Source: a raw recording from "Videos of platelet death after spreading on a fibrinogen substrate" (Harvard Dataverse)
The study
The deposit holds three distinct single-channel epifluorescence videos of blood platelets on a 100 µg/ml fibrinogen substrate. It was made to record platelet fate, including death, after spreading; not every platelet shown necessarily dies. Species, label and any agonist are not recorded, and there is no designated control.

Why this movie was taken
It is a brief view of the last of five fields in one video, split at stage jumps; fields from one file are not independent experiments. It has 7 frames (source frames 296-302 of 302), and this field's earlier history is not shown. Whether flow was applied is not recorded. Grey is the single fluorescence channel; a membrane or surface label is inferred, and brightness is not a known readout of calcium or viability. Scale is about 0.096 µm per pixel, field 46 x 34 µm. Frame interval, real times and time since adhesion are unknown. Focus and stage position vary, so whole-field blur, shifts or brightness changes are likely instrumental. The brightest areas may be saturated. Frames are the green component of a lossy pseudocoloured AVI, cropped, 4x4 averaged, with fixed contrast and no registration or bleach correction.

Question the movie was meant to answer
What do platelets on fibrinogen look like in this field, and does their shape or surface change over these few frames?

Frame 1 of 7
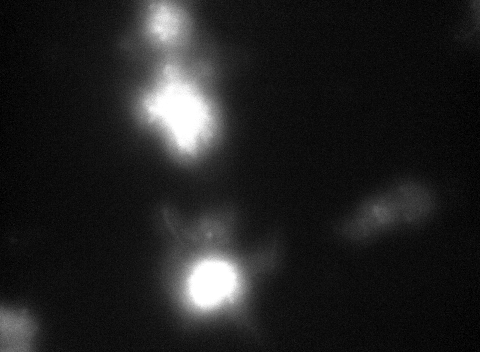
Platelets are small, anucleate cell fragments that stick to fibrinogen mainly through integrin αIIbβ3. In other work, outside-in signalling from that integrin drives actin into filopodia and lamellipodia, while a marginal microtubule ring and myosin II reshape the cell from disc to flattened sheet. After spreading, some platelets die: sustained calcium entry and mitochondrial failure let calpain cut the cytoskeleton, and the membrane then rounds, balloons or blebs. This deposit follows such fates, and these few frames can test only whether shape or surface changes late in one field.

The platelets here are already attached and differ from one another, but the field is out of focus, so their smooth, rounded outlines cannot be read as rounding of the cells. One has a bright, thick centre, blurred to about 5 µm across, with faint processes and thin material extending from it, so it is probably spread rather than spherical. Above it lies a mass roughly 7 by 9 µm, large enough to be a small aggregate or a single swollen or blebbing platelet, with a smaller body close by. A dim, elongated object to the side, about 9 µm long with a brighter spot, holds much less label and could be one thin platelet or several small bodies. If the label is in membrane, the brightest bodies probably hold thicker or folded membrane, but dye uptake could also explain them, and saturation hides their interiors. Nothing here establishes death.

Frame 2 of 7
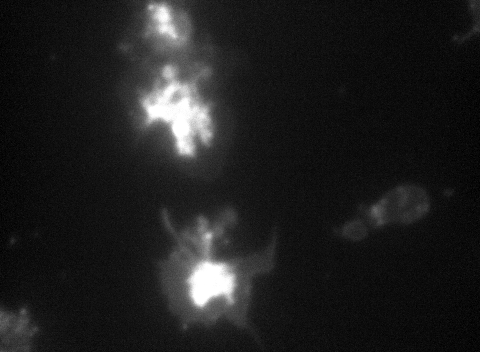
The platelets have probably not remodelled here: sharper focus across the whole field now reveals structure that was hidden, with positions and main processes unchanged. The lower platelet has a thin sheet about 9 µm across around an irregular, bright central mass, with tapering processes and a branched, knobbed extension at its margin. That is the "fried egg" form of a spread platelet, in which, from other work, granules and the coiled microtubules left from the marginal band fill the centre [PMC10465724] while actin supports the flat edge. Next to the knobbed extension, a curved process runs unbroken from its free tip back past rounded, bleb-like outlines to the thick centre. The processes could be filopodia or retraction fibres.

The mass above resolves into branching, knobbly lobes with gaps, fitting a small aggregate or heavily folded membrane, and the small body above it holds a bright granular strand beside a dim, rounded balloon. The dim, elongated object is two rounded bodies, about 5 and 2.5 µm long, with brighter material between them. The larger has brighter patches across its face and along its edge. A membrane label would outline balloons or vesicles this way, with folds or remnants forming the patches, possibly in a dying platelet, but their formation was not seen.

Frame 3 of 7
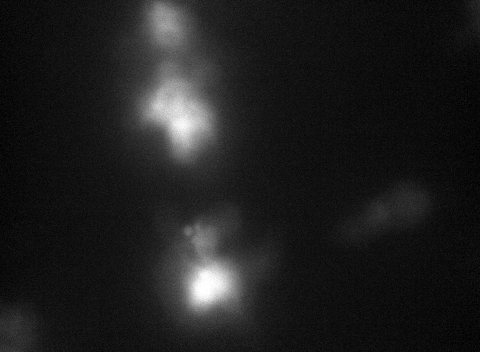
No platelet visibly remodels over this interval. The whole field has blurred at once while every body keeps its place, so the lost lobes, processes and sheet edge are explained by focus and give no evidence of retraction or death, although a small change in a thin process would be hidden.

The shift does reveal depth. Beside the spread platelet's branched extension, a bead just under 1 µm across and one or two smaller granules stay fairly crisp while the sheet blurs away, so they lie in a different plane. Because the sheet lies on the fibrinogen, that plane is probably above it, and some of the extension probably rises free of the substrate. The beads could be small membrane blebs, microvesicles still attached, or knobbed ends of processes. In other work, blebs form where membrane detaches from the actin cortex, and calpain cleavage promotes shedding. The bead was not distinct before, but focus alone could explain its appearance, so I cannot call it newly formed.

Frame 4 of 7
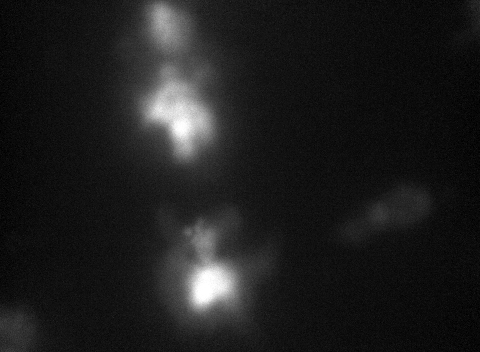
The platelets hold their gross shape and positions, but the field is still clearly out of focus, so fine remodelling cannot be judged. Focus is only slightly better: the mass above regains its coarse outline without its gaps or fine projections, and the lower platelet's sheet and side wing return as haze, so the sheet has not been lost. Two faint patches flanking the branched extension lie where the curved process and the rounded knobs stood when last in focus, so they are probably those and not continuous sheet.

The bead beside that extension does the opposite, growing slightly fainter as the rest sharpens. This supports my earlier reading that it sits in a different plane, probably above the substrate, and fading with focus is no sign that it collapsed or was shed. It also keeps its place beside the stalk. A free vesicle this small would be expected to drift by Brownian motion, so it is probably tethered by membrane or adhesion, although the frame interval is unknown.

The dim pair of rounded bodies keeps about the same overall size, with the brighter spot still between them. If they are balloons, they are not visibly swelling or bursting here, which cannot show whether the platelet is alive.

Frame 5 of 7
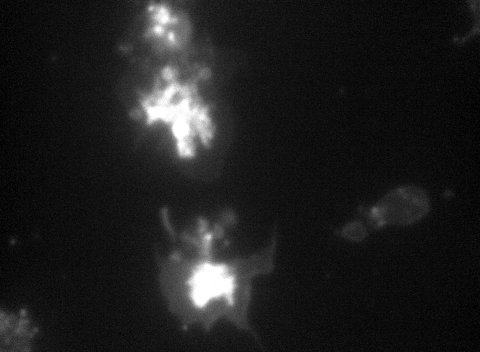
The platelets keep their main outlines, but with focus restored several small parts have rearranged since frame 2; when in the blurred interval is unknown. On the lower platelet, the curved process has lost its inner half: a stretch of nearly 3 µm that joined it to the thick centre is gone, while the outer rod stays put beside rounded, bleb-like knobs. The root may have broken, retracted or lifted out of focus, and the rod is probably still held by adhesion. In the small body above the mass, the bright strand is now separate granules, shifted by about half a micrometre. A knob about 1 µm wide also stands beside the lobed mass where only a faint point was seen, possibly a tethered bleb that swung into view or swelled. Neighbouring lobes match frame 2, so stage or focus shift does not explain these changes.

The thin sheet still has scalloped, inward-curving edges between pointed corners, some drawn into fine fibres. A sheet under tension between fixed adhesions takes this form. Probably actomyosin pulls inward while αIIbβ3 contacts hold the corners; in other work, spread platelets concentrate traction in peripheral hotspots [PMC10465724]. No edge is seen moving.

The lobed mass has a very faint skirt beyond its lower edge, perhaps lamella. The dim pair has not swollen, but the patches on its larger body differ from frame 2, so material inside or on that membrane is probably mobile.

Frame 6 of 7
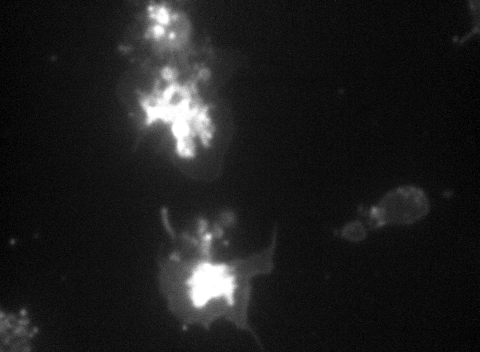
The lobed platelet mass now appears to rest on a thin spread sheet, revealed by slightly sharper focus and not by new growth. The faint skirt from frame 5 has a continuous, smoothly rounded edge about 2 µm beyond the lower and side lobes, and a fine fibre runs outward on the opposite flank. The sheet probably marks earlier spreading, with membrane since gathered into the lobes; a platelet in another field of this video has the same lobed centre on a faint, broad sheet, which favours one spread platelet over an aggregate. Its convex edge contrasts with the scalloped, tensed margin of the lower platelet, so its cortex may pull less or be anchored more evenly. A very dim membrane balloon would also give a rounded outline.

The knob beside the mass, about 1 µm wide before, is gone, leaving the faint point already present in frame 2, and the mass's nearby edge has brightened about 1 µm away. Since the field is sharper and neighbouring knobs persist, general defocus is unlikely; a tethered bleb probably swung toward the mass, collapsed or left the focal plane. The dim pair keeps its size, but bright patches now gather along one end of its larger body while the smaller body is unchanged. Such local shifting fits loose membrane or remnants moving in or on a balloon.

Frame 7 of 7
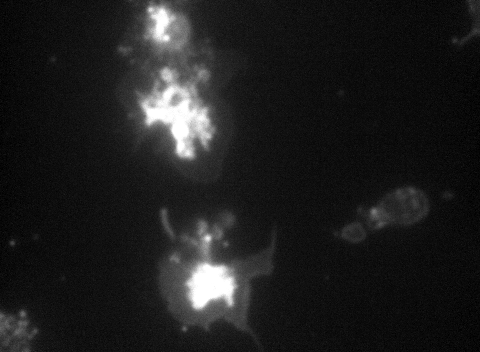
The spread platelets hold their form to the end of the clip, but the small body above the lobed mass probably rearranges again. Its bright granules, separate in frame 6, now form a nearly continuous strand, two of them having shifted by about half a micrometre; the dim, rounded balloon beside them, about 3.5 µm across, keeps its outline. Neighbouring lobes stay put and focus is equally sharp, so neither a stage shift nor a general focus change explains this. A similar strand was present in frame 2 before the granules separated, so this looks more like back-and-forth movement than fusion. Loosely tethered membrane or granules jostled by Brownian motion would behave this way, and no new bleb is evident.

The faint point beside the mass stays in place, and the knob seen there in frame 5 has not returned. The larger body of the dim pair changes its pattern again, from patches gathered at one end to a beaded network across its face, while its outline and its small partner stay the same. Folds on a loose membrane or internal remnants that move inside a balloon could produce this; it does not show whether the platelet is alive.

The lower platelet's scalloped sheet and fibres persist, fitting stable anchorage, and the curved rod remains cut off from the thick centre. These frames show varied late forms, with no demonstrable death event.

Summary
Platelets bind fibrinogen mainly through integrin αIIbβ3. In other work, its signals drive actin-based spreading, myosin II then tenses the flattened cell, and dying platelets bleb or balloon. These platelets had already adhered, and over frames 1-7 (real times unknown) they held their main outlines while some small parts moved. Frames 1, 3 and 4 are defocused, so most detail that vanishes there was not lost. In sharp frames 2 and 5-7, the lower platelet keeps a thin, scalloped sheet around a thick centre, probably tensed between anchored corners, with a knobbed extension whose beads partly lie in another plane. Between frames 2 and 5, a curved process beside that extension loses its inner half, leaving an isolated rod. A lobed mass, probably one spread platelet, sits on a fainter, smooth-edged skirt; a 1 µm knob beside it stands out in frame 5 only. Granules in the body above form a strand in frame 2, separate in frames 5-6 and form a strand again in frame 7. A dim pair, possibly balloons, neither swells nor bursts, but the bright patches on its larger body shift in each sharp frame. No spreading, retraction of a sheet or death event is demonstrable.

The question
The movie partly answers it. Frames 2 and 5-7 clearly show varied late forms: a spread platelet with a tensed sheet and probable retraction fibres, a knobbly mass on a faint skirt, granular bodies and a balloon-like pair. Gross shape is stable from frame 2 to frame 7. Surface detail does change, but only locally: the process, the knob, the granules and the patches change while neighbouring structures match closely, so stage shift or general focus does not explain them. Single-plane imaging cannot separate true loss from movement out of focus. With no frame interval, earlier history or viability marker, rates cannot be given, and live and dead platelets cannot be separated.

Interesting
First, patches in the larger dim body and granules in the upper body rearrange without any change of outline, and the granules return to a strand. Loose membrane or remnants jostling in a ballooned platelet could do this. Confidence is high for the movement, low for its identity. In one study, washed platelets on fibrinogen ballooned only when thrombin or another agonist was added [PMC5459805], and no agonist is recorded here. Test with fast z-stacks, annexin V, a mitochondrial potential dye and an actin label.

Second, the curved process loses nearly 3 µm at its root between frames 2 and 5 while its outer rod stays in place. Confidence is high for the change in image, moderate for breakage or retraction over lifting out of focus. Test with timed confocal stacks, interference reflection imaging and calpain inhibition.

Third, the lower platelet's sheet curves inward between pointed corners, whereas the lobed mass's skirt curves outward (frames 5-7). Neighbours may differ in contractility or anchorage, or the skirt may be a dim balloon. The shapes are clear, but the mechanism is a guess. Test with traction microscopy and blebbistatin.

